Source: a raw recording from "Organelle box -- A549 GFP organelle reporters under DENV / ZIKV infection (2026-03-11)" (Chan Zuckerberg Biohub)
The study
Live A549 human lung adenocarcinoma cells, each well carrying one GFP-tagged organelle marker, were imaged in 3D every 6 h on a spinning-disk confocal, in two uninfected replicate wells, one Dengue-infected and one Zika-infected condition. The collection lets organelles be compared across infection and control.

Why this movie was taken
It is one uninfected control field (well B3) of the PNPLA2 set, which has 17 control fields (wells A3, B3), 9 Dengue and 9 Zika. It was not chosen for what it shows and may be uneventful. Left: GFP-tagged PNPLA2, a marker for lipid droplets, as the archive's maximum projection (may not span the whole cell depth), gamma 0.7, fixed contrast; the brightest parts can saturate. Right: label-free phase of the same field, one plane, reconstructed from brightfield. Scale 0.353 µm per pixel. Only 4 frames, at 0, 6, 12 and 18 h after the first; no virus in this well. Cells can move, divide or detach unseen between frames. Bleaching, drift and focus are not corrected. The archive's machine-predicted nucleus and membrane channels are not shown.

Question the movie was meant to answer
Without virus, how is the PNPLA2 signal distributed within and between cells, and do it, cell shape, number or position change over 18 h?

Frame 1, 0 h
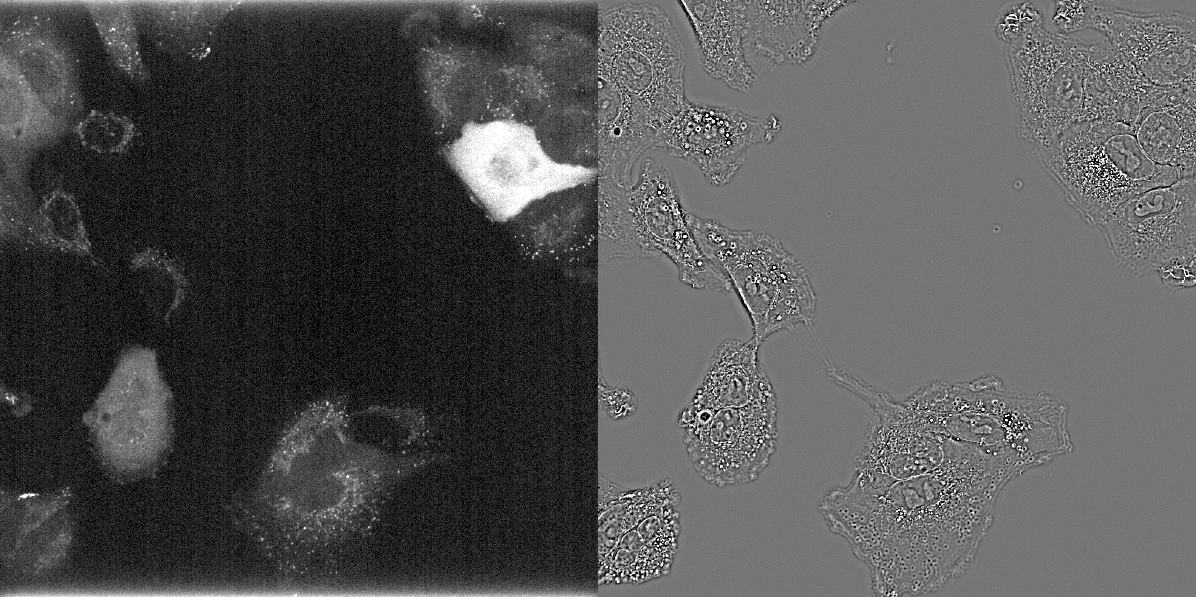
These uninfected A549 lung carcinoma cells store surplus fatty acids as triglyceride in lipid droplets. PNPLA2, also called ATGL, starts the breakdown of that store. From other work, it clips the first fatty acid from triglyceride, is activated by ABHD5 and restrained by G0S2 [PMC3198459], and reaches droplets with help from the GBF1/COPI trafficking machinery [PMC3138737]. Dengue virus is known to tap droplet lipid [PMC3185800], so this well sets the baseline for how PNPLA2 placement and the cells vary without virus.

At the start the culture is sparse: spread, adherent cells sit in small islands with open substrate between them, and some stay joined by thin processes. PNPLA2 differs strongly from cell to cell. In the lower island puncta crowd around the nuclei and scatter outward, as expected for droplet-bound enzyme. In the granular cells of the left-hand chain, the signal is a faint ring or crescent that hugs the nucleus and only partly coincides with the coarse phase granules, so enzyme on the ER or autofluorescence is as possible there as droplets. An oval body below the chain, holding two nuclei, has mostly diffuse PNPLA2 that is shut out of a vacuole-like body also seen in phase, and one cell in the right-hand island is so full that saturation could hide any puncta. Unequal expression of the tagged protein probably explains this, with excess enzyme left in the cytosol once droplet sites fill, although differing lipid stores could contribute. Phase granules are too varied to count as droplets on their own.

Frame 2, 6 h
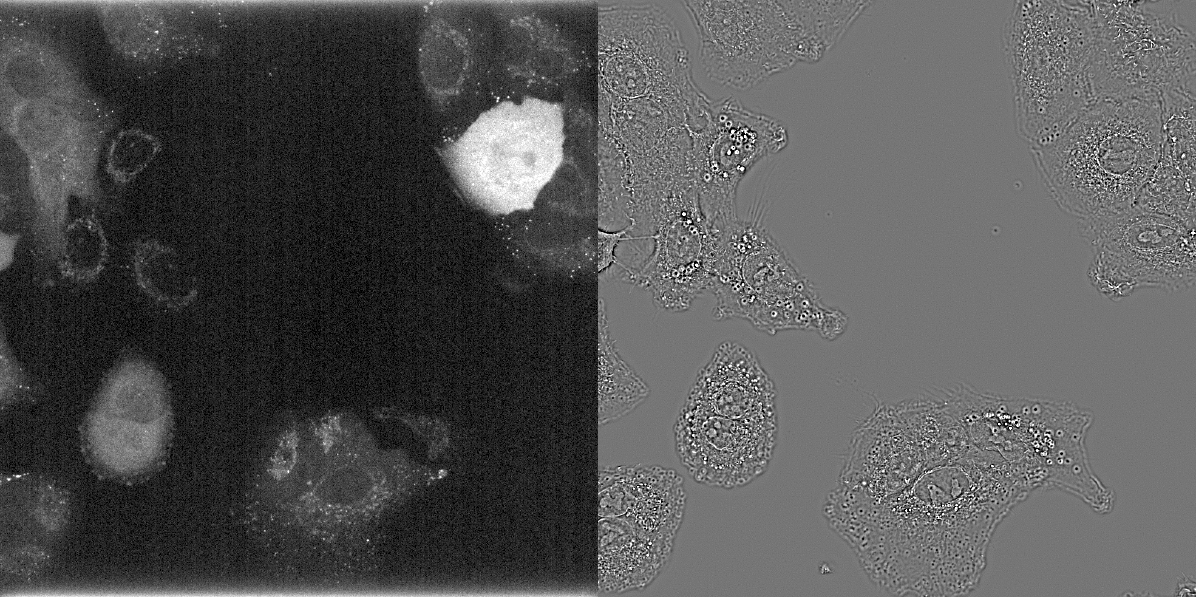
The uninfected cells are remodelling their shape and contacts, while each keeps much the same PNPLA2 pattern. The brightest cell, in the right-hand island, has drawn in its tapered arm and become a broad polygon, and its phase granules now surround the nucleus instead of crowding to one side. Its PNPLA2 remains diffuse but is roughly a tenth less intense while the cell covers more area, so its summed signal has not fallen; spreading thinner explains this without enzyme loss, though saturation at 0 h hides part of the change.

The left-hand chain has released the oval body below it, the thin process toward the lower island is gone, and that island has extended a new arm away from the chain. Actin-driven protrusion and weakened adhesion probably underlie this.

PNPLA2 still rings the nuclei of the chain cells and dots the lower island, so the pattern persists during migration, though individual puncta cannot be followed across 6 h. The oval body stays largely diffuse, but a sharp step in PNPLA2 now crosses its whole width between the two nuclei, with the lower part brighter. Such a step suggests two closely apposed cells with different enzyme levels or thickness; the upper nucleus, which also excludes some PNPLA2, explains only part of it. New cell edges enter from the left; no division is evident.

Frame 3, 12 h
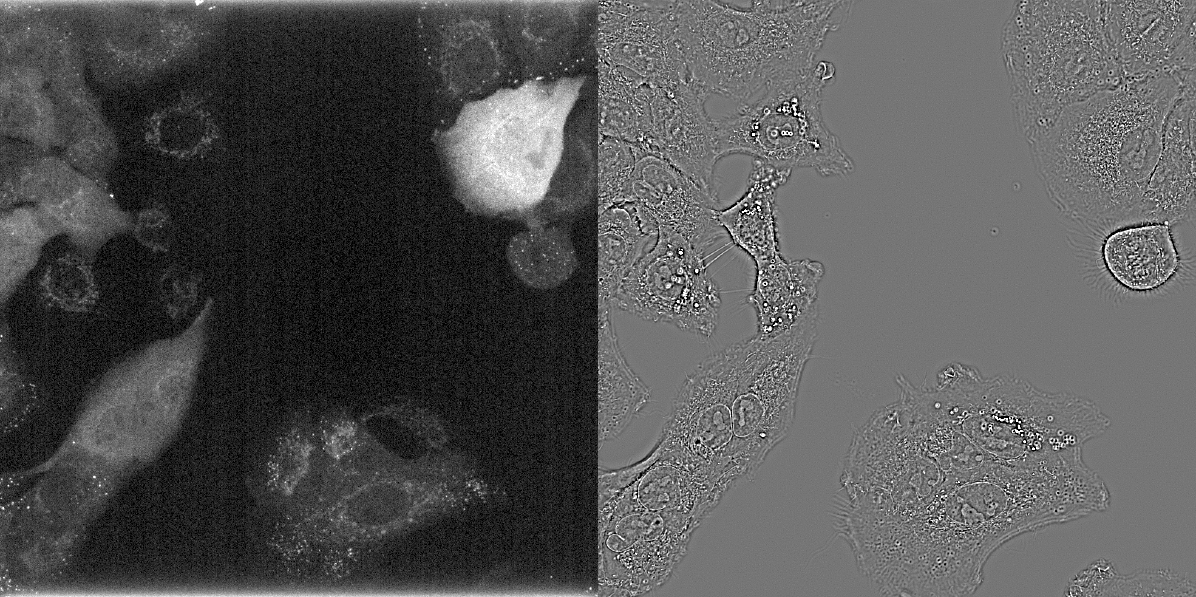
The uninfected culture is probably proliferating as well as moving. Where one granular chain cell sat at 6 h, two smaller cells now lie joined by a narrow neck, each with a small, faint PNPLA2 ring. They are probably daughters that shared its granules and enzyme, although division itself was missed and a neighbour could have moved in. A cell at the base of the right-hand island has rounded up, ringed by retraction fibres. Mitotic rounding is likely, but no chromosomes are resolved and detachment is possible. Its PNPLA2 puncta persist and now scatter through the whole cell, as expected if rounding gathers the cytoplasm into a smaller, thicker body.

The oval body has stretched into a spindle reaching from the lower-left cells to the chain, presumably by actin-driven spreading. Its two nuclei now abut, and no PNPLA2 step separates them any longer, so it could be one binucleate cell or two tightly overlapping ones.

PNPLA2 stays diffuse in the spindle and the brightest cell. In the lower island more of the puncta lie far from the nuclei: about a third are beyond 20 µm, against roughly a fifth before, in clusters at the arm's base and in the broad lower part of the island. Droplet transport, enzyme recruitment, nuclear movement or a focus shift could produce this.

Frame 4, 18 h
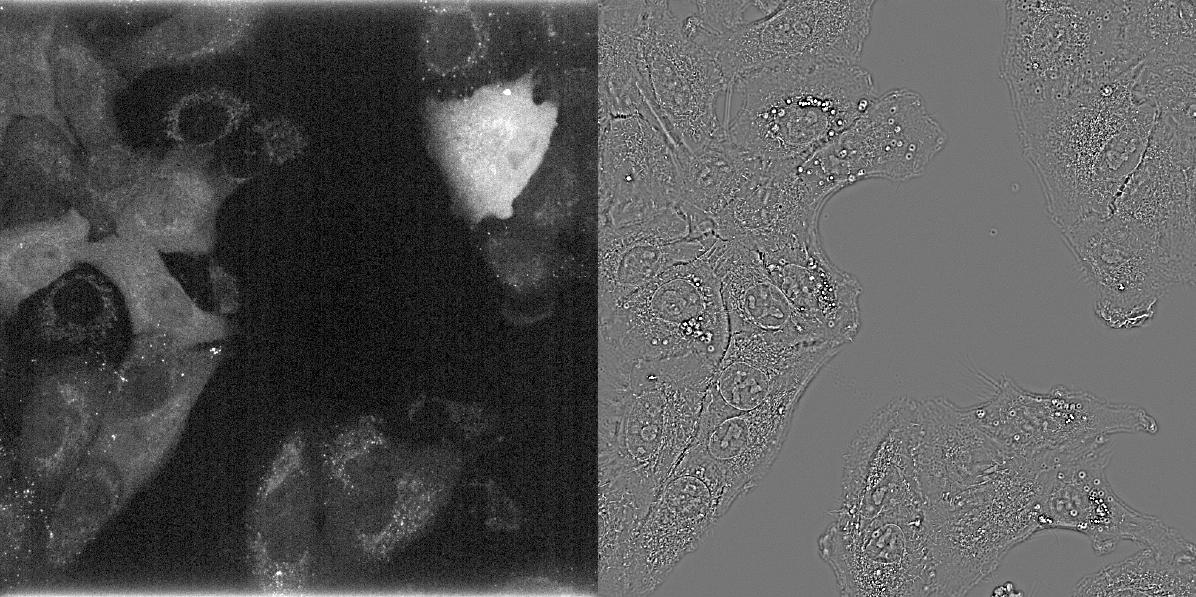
The uninfected cells have closed ranks on the left. Cells with diffuse PNPLA2 have pushed in around the granular ones, joining the former spindle and chain into a nearly continuous sheet, presumably by migration and new cell contacts, perhaps with growth. Cells now cover more than four fifths of the left side, up from about 70% at 12 h. The two suspected daughters seem to have parted, one beside the upper ring cell and one at the sheet's edge, though their identities are uncertain.

At the right-hand island's base, a flat cell with a ruffled tip has replaced the rounded one, much like the cell there at 6 h. Re-spreading, perhaps after mitosis, now looks likelier than detachment, but no clear daughter pair is visible. The lower island has loosened into elongated, armed cells; two granular, PNPLA2-faint cells lie where one was obvious, so an unseen division or arrival is possible.

PNPLA2 still rings granular cells and fills the brightest cell. Where the spindle lay, two nuclei now sit on opposite sides of a sharp PNPLA2 border: one in a dimmer area dotted with bright puncta, the other in a brighter, mostly diffuse one. They therefore probably belong to different cells, and many of the new puncta may have come with a punctate neighbour rather than formed in the spindle. Puncta in the lower island again lie nearer the nuclei. Droplet movement, enzyme recruitment, shape change or focus could explain this, so placement varies without virus.

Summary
These uninfected A549 cells hold fat in lipid droplets, and PNPLA2 starts its breakdown by cutting triglyceride. In other work, ABHD5 activates the enzyme, G0S2 restrains it [PMC3198459], and GBF1/COPI trafficking delivers it to droplets [PMC3138737]. At 0 h, sparse islands already differ: some cells carry scattered PNPLA2 puncta, as expected on droplets, some only a faint perinuclear ring of less certain origin, while others hold it mostly diffuse, probably as excess cytosolic enzyme. By 6 h the cells have reshaped and released contacts, while each keeps much the same PNPLA2 pattern. By 12 h two smaller granular cells stand near where one was, probably daughters. A cell at the right-hand island's base has rounded up on retraction fibres, and the oval body with two nuclei has stretched into a spindle. By 18 h the left-hand cells form a nearly continuous sheet, a flat cell occupies the rounded cell's place, and the lower island has loosened. Cell cover rises from about 44% to 69% of the field. Migration, contact formation and probable division thus proceed while PNPLA2 patterns largely persist.

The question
The movie answers it partly. All four frames show PNPLA2 as perinuclear rings, scattered puncta or diffuse signal, and the differences between cells exceed most changes within a cell. In the lower island more puncta lie far from the nuclei at 12 h (about a third beyond 20 µm) and fewer at 18 h, but shape change and focus could contribute. The brightest cell stays diffuse and dims at every frame, by at least a quarter over 18 h; to 12 h it also spreads without losing summed signal, so thinning suffices, but the later fall could include bleaching or enzyme loss. Cell shape and position clearly change (6–18 h). More cells occupy the left by 18 h, but entry, movement and unseen division cannot be separated, so proliferation is unproven in this field; a neighbouring field of the same well does show a rounded cell and a furrowed, dividing pair. Six-hour gaps also prevent tracking droplets, and one field cannot represent all controls.

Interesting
1. Cells with the coarsest refractile granules often have faint PNPLA2 rings, while brighter, diffuse cells have finer granules (0–18 h). Excess lipase might shrink droplets, as transfected ATGL does in other cells [PMC3669214], or lipid-rich cells might express less. The rings coincide only weakly with the coarse granules, so these may not be droplets and the ring may be ER enzyme or autofluorescence. Confidence is moderate for the pattern, low for cause. Test with a neutral-lipid dye, untagged cells, a catalytically dead PNPLA2 and the inhibitor NG-497, which acts on human ATGL [PMC9011347].

2. The oval body contains two nuclei from 0 h, and they abut at 12 h. It could be one binucleate cell, but at 6 h a sharp PNPLA2 step crosses it between the nuclei, and at 18 h the two nuclei in that place lie on either side of a PNPLA2 border. Two tightly joined cells that move together are therefore at least as likely. Confidence is moderate, since nuclei cannot be followed across 6 h. Test with DNA and membrane labels and faster imaging.

3. The two suspected daughters at 12 h share coarse granules and faint PNPLA2 rings. Granule content and expression level may be inherited together. Confidence is low because division was missed. Test by lineage tracking every 10 minutes with a lipid dye, comparing sisters with unrelated neighbours.

